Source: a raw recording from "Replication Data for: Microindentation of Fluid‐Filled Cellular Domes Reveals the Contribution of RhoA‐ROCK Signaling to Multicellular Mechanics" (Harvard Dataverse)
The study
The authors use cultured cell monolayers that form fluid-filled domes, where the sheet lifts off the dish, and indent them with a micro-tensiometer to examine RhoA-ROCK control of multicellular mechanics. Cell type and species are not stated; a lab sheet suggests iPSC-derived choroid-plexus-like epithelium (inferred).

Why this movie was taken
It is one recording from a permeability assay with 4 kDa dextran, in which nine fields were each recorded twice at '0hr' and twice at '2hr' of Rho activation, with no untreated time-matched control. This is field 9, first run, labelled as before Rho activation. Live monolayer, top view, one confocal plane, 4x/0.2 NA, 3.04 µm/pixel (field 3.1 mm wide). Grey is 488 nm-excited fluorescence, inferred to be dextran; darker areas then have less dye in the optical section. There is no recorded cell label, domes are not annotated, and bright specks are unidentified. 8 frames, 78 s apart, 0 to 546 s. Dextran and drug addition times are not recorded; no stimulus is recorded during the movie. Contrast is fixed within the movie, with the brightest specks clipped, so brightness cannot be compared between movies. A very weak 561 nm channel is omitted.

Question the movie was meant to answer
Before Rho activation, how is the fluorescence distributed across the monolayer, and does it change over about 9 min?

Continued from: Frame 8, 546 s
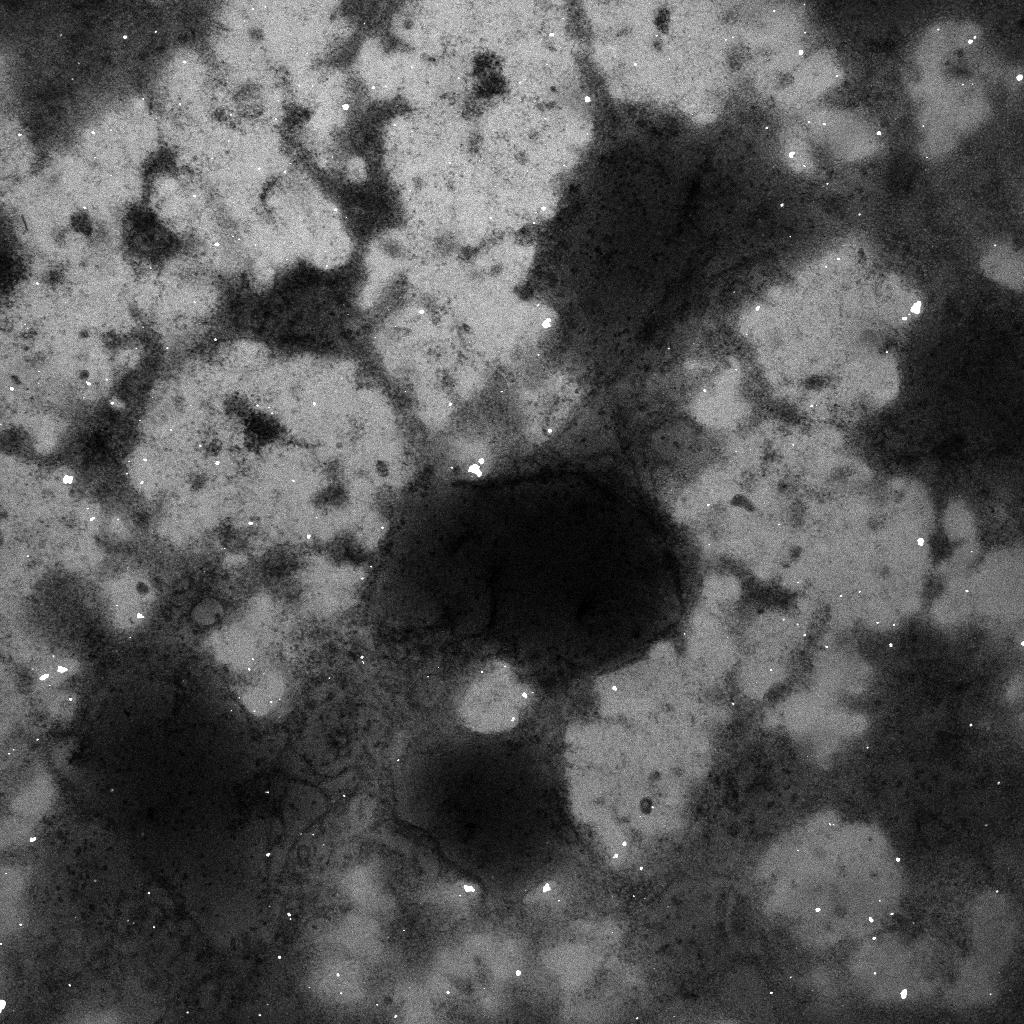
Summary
A dome-forming epithelium separates the medium above from the fluid beneath. In such sheets generally, ion pumping draws water to the basal side, tight junctions limit backflow, and actomyosin tension resists the resulting stretch [PMC10690596]; this movie measures none of these directly, and choroid plexus, if this is that tissue, normally secretes apically [PMC5508927]. If the signal is dextran, the dye is already patchy at 0 s. Lobed dye-rich territories adjoin dim ground and large dark areas that are probably domes, where cells and fluid exclude or displace dye. From 0 to 546 s these areas neither visibly fill, swell nor collapse, and the territories keep their margins. Freely diffusing 4 kDa dextran could spread a few hundred micrometres in that time, so tissue probably maintains the pattern.

Meanwhile, loose material moves. A clump crosses a territory's edge by 156 s, moves fastest from 156 to 234 s, nearly stops but pivots between 312 and 390 s, then moves on and is gone by 546 s. Smaller specks drift more slowly, mostly toward one side throughout, over still tissue, consistent with an uneven current.

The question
The movie answers this partly. The fluorescence is patchy before Rho activation: high in lobed territories and lowest in the presumed domes (0 s). Over about 9 min it does not redistribute: the large oval's area stays constant to within about 1.5%, and only loose material changes place. Overall brightness does change, rising 5–8% by 546 s with a dip at 312 s. Domes and dye-rich areas rise nearly in proportion, and two other baseline fields show the same course, so the cause is probably the lamp, detector or shared bath and not leakage through this sheet; a leak much smaller than this drift would be hidden. The movie does not show whether the barrier is tight. Dye-addition time is unknown, one plane cannot place dye above or below the cells, and slow leakage, balanced exchange or prior equilibrium would look alike. One field without a time-matched control gives a baseline, not a permeability.

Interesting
1. The tissue forms thin, curving dark lines along the large oval's rim and across dim ground, and they persist throughout. They could be folds or hinges where sheet meets dome, possibly tension-bearing. I am confident they persist, unsure of their nature. Confocal stacks with membrane and phospho-myosin labels would test this, followed by ROCK inhibition.

2. Small dark spots stipple the dye-rich territories, and most spots about 10 µm or larger, including the ring-like body, are still in place at the end. They differ from field to field, so they belong to the sample and are not detector noise. Some could be dye-excluding cells or blisters projecting into a dye layer. I am confident they persist, unsure what they are. Higher magnification with nuclear and membrane labels would identify them.

3. Specks drift at different rates over still tissue, and the large clump first moves against their shared drift, then turns, stops, pivots and restarts. In two other fields recorded during the same run, the specks drift in other directions, so no single uniform flow crosses the dish. Height-dependent flow and transient adhesion are plausible, convection likely, and cilia speculative. I am confident in the uneven motion, not its cause. Tracking tracer beads at known heights, with temperature control and acetylated-tubulin staining for cilia, would help separate these.

